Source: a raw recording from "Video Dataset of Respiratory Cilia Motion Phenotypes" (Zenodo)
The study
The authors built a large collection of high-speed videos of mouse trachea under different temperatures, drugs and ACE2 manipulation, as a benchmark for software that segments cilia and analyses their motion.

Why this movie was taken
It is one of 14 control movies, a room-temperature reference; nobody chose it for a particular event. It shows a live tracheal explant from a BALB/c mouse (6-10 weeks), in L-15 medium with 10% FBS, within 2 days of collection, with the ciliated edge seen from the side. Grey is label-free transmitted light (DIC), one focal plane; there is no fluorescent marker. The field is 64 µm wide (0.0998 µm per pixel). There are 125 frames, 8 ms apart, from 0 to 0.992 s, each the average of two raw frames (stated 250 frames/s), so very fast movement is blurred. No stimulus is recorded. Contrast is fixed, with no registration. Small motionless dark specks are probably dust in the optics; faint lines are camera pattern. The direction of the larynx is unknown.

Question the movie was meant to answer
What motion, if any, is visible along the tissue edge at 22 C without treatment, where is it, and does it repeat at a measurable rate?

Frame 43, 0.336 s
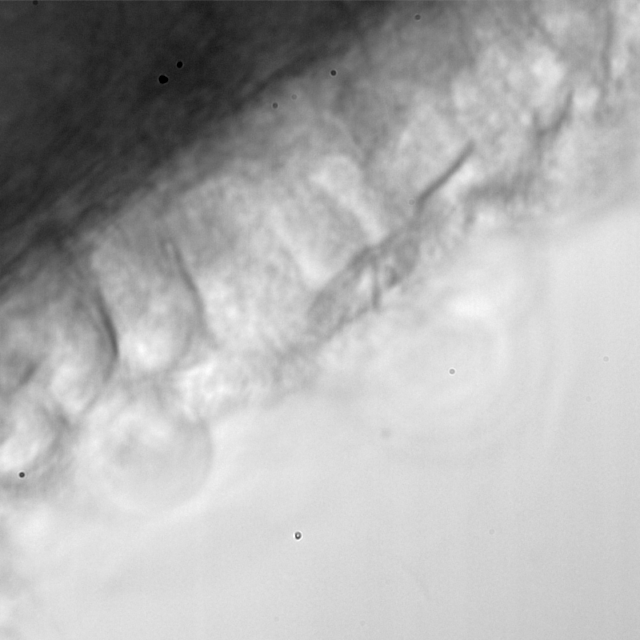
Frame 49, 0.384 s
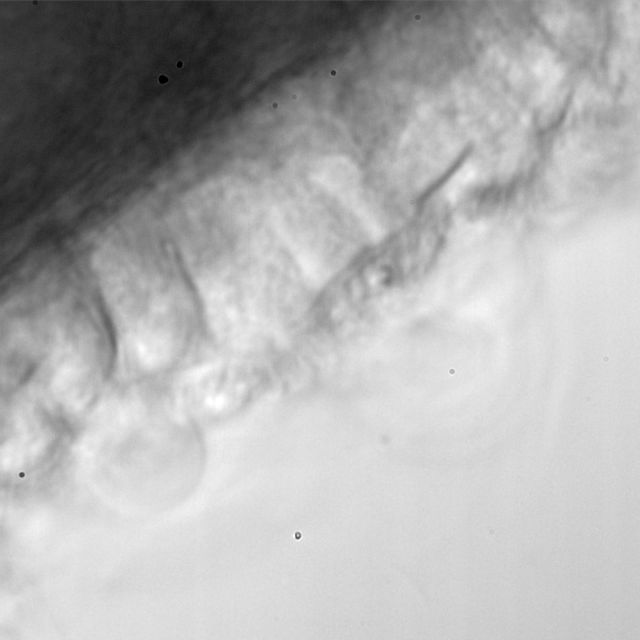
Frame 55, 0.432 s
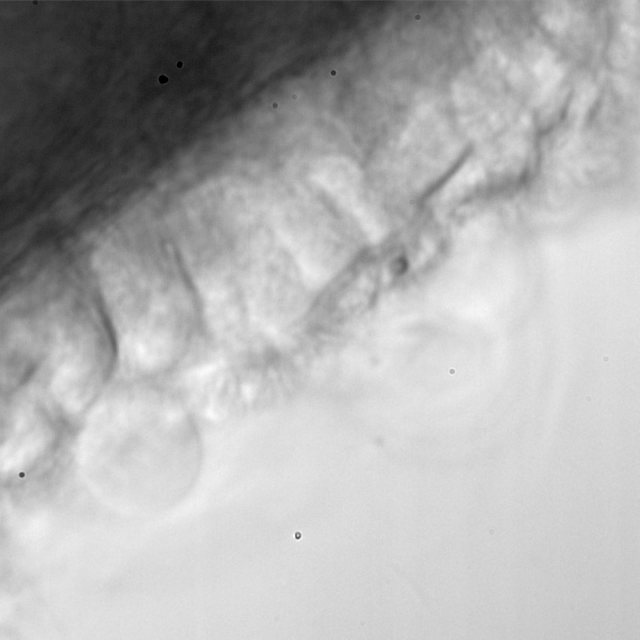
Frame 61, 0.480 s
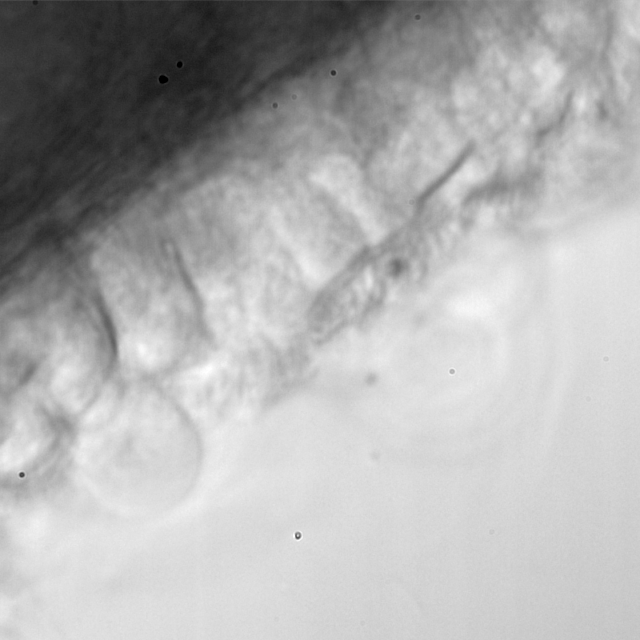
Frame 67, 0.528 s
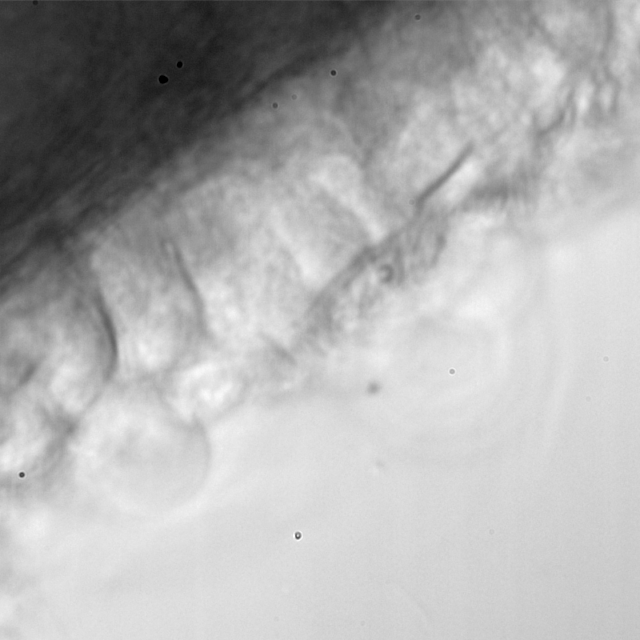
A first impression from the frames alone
The two halves of one ciliated patch slip in phase by about 0.4 cycle, with the break near a cell border. Seen: the fringe nearer the dome reaches its compact, sharp-edged form near 0.33, 0.475, 0.605, 0.74 and 0.87 s. The hook in the far half opens near 0.384, 0.52, 0.672, 0.812 and 0.972 s. The lag from compact fringe to hook therefore grows from about 0.05 s to about 0.10 s, or roughly 0.4 cycle in 0.6 s. This matches the separate estimates of about 7.6 and 6.8 Hz. At 0.872 s the compact near half coincides with a row of shafts on the far side, whereas at 0.336 s it did not. The break lies at the dense body, close to where a bright columnar element and its lateral border meet the apical surface. Inference: two neighbouring multiciliated cells may run at their own intrinsic rates, only weakly coupled by the fluid, so the phase boundary would follow a cell boundary. The notes recorded different rates but not the accumulating slip or its alignment with a border. The slip could matter for software that assigns one beat frequency per patch. Landmarks were judged by eye and each is good to about 8-16 ms.

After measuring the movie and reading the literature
Neighbouring stretches of airway cilia beat at different rates
In a one-second film of mouse windpipe, two neighbouring stretches of what looks like one carpet of cilia beat at about 7.7 and 6.6 times a second with an abrupt change between them, so one gains most of a beat on the other within a second; two of three other films show the same kind of abrupt, unlocked change.

What could not be shown comes first. Whether the break follows a cell border needs a membrane label; with visible lateral lines only 1 of 4 steps matched, no better than chance at 1 um tolerance. Weak fluid coupling as the cause was not tested.

What is seen is firm. In this untreated mouse trachea the two halves of one ciliated patch beat at about 7.7 and 6.6 Hz, and the change is abrupt. A synthetic smooth gradient never changed by more than 0.40 Hz over 3 um; the data change by 1.6 Hz, and both rhythms coexist at the break. Cilia hold phase inside each half (locking 0.96 and 0.90) but not between halves (0.16). The near half gains 0.66 cycle (0.50-0.84) over the reader's interval and about one cycle over 0.064-0.928 s, more than the 0.4 reported.

The dense body at the break is not the cause of the slip. Without the cilia around it, the slip runs at 0.94 and 0.92 cycle/s in the first and second parts of the clip. With them it speeds up late, so cilia beside the body slow down; why is unknown. Against a simple picture, the layer nearest the tissue slips less (locking 0.42 with the body excluded), and the far half has a small internal slip.

Could the imaging make this? Drift is negligible. Unpooled pixels show the same split, and averaging frame pairs still samples each beat about 16 times. One focal plane superimposes depths, so the two rhythms could belong to cells at different depths rather than side by side. One second is too short to exclude later relocking.

Over three movies 11 of 12 adjoining steps were unlocked; one small step stayed locked. Plateaus were selected by frequency, so this count is partly circular. In m1_22 the test could not be made, as only 14 of 63 bins formed plateaus. Plateaus are 4-15 um long, so one cell per plateau is only an inference.

The kind of phenomenon is known. The nearest paper opened reports frequency patches in zebrafish nose, with single labelled cells matching their patch and only local synchrony (PMC9940908). A mouse trachea study describes wild-type cilia as mostly beating in unison (PMC8008965), which these movies do not show. The dataset record does not mention it; the dissertation could not be read. What is left is a measured running slip across one sharp boundary in mouse trachea, and a practical warning: one beat frequency per field, or per visible patch, can average unlocked oscillators.

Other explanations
1. Smooth frequency gradient across one coherent patch: rejected for this boundary (0.40 Hz or less in gradient surrogates against 1.6 Hz; two tones coexist). About 2%.
2. Drift, pooling or landmark error: rejected. Drift is 0.2 px or less, unpooled pixels show the same split, within-half phase is locked. About 2%.
3. Dense body slows nearby cilia: tested. The slip stays at 0.92-0.94 cycle/s when the cilia around the body are left out, so as sole cause about 3%. It, or something at that place, may explain the extra late slowing beside it, which is confined there; cause untested.
4. Two layers of cells at different depths superimposed in one focal plane: cannot be excluded; it would still be cilia with different rates, but not necessarily side-by-side neighbours. About 15%. The weaker slip in the layer nearest the tissue may reflect mixing.
5. Stretches are groups of cells: possible, given plateaus up to 15 um. About 35%, overlapping with rival 4.

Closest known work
Nearest: PMC9940908 (passages opened; eLife 2023), zebrafish nose: beat frequency is organised in patches stable over time; a labelled single cell matches its patch better than the rest of the carpet; synchrony is local. Same: frequency patches, local not global synchrony. Different: other organ and animal, coherence range about 20 um that may cross several 4-5 um cells. It cites Feriani et al. 2017 (human airway cells) as agreeing; not opened. Left as new: a measured running slip across one sharp boundary in mouse trachea seen in profile.
PMC8008965 (passages opened): wild-type mouse trachea, most cilia 'beat in unison' at 9.8 +/- 0.84 Hz; uncoordinated neighbours are described in nNOS knockouts. Differs: these untreated edges are not in unison.
PMC6467870 (passages opened): finite coordination length of human airway cilia; no boundary-level phase.
PMC12566158 (passages opened): cell-by-cell beat frequency in mouse trachea; no phase comparison in the passages read.
PMC3973360 (not opened; abstract): synchrony and slips of two Chlamydomonas flagella.

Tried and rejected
Fourier phase correlation for drift returned exactly zero, probably locked to fixed camera pattern; replaced by least-squares gradients. 1 Hz FFT maps were too coarse. Flat and gradient surrogates did not give the step. Alignment of steps with lateral lines: 1 of 4, not better than chance at 10 px. Dense body as cause of the slip: rejected by exclusion. Repeat in m1_22: withdrawn, since few bins form plateaus. Regular 10-11 um spacing seen in the first strip: not general (4-15 um). A frequency ramp inside the far half opposing its faster neighbour, considered as a novel case, was dropped: the late slowing is confined to the cilia beside the body. Reader's 0.4 cycle: not reproduced (0.66).

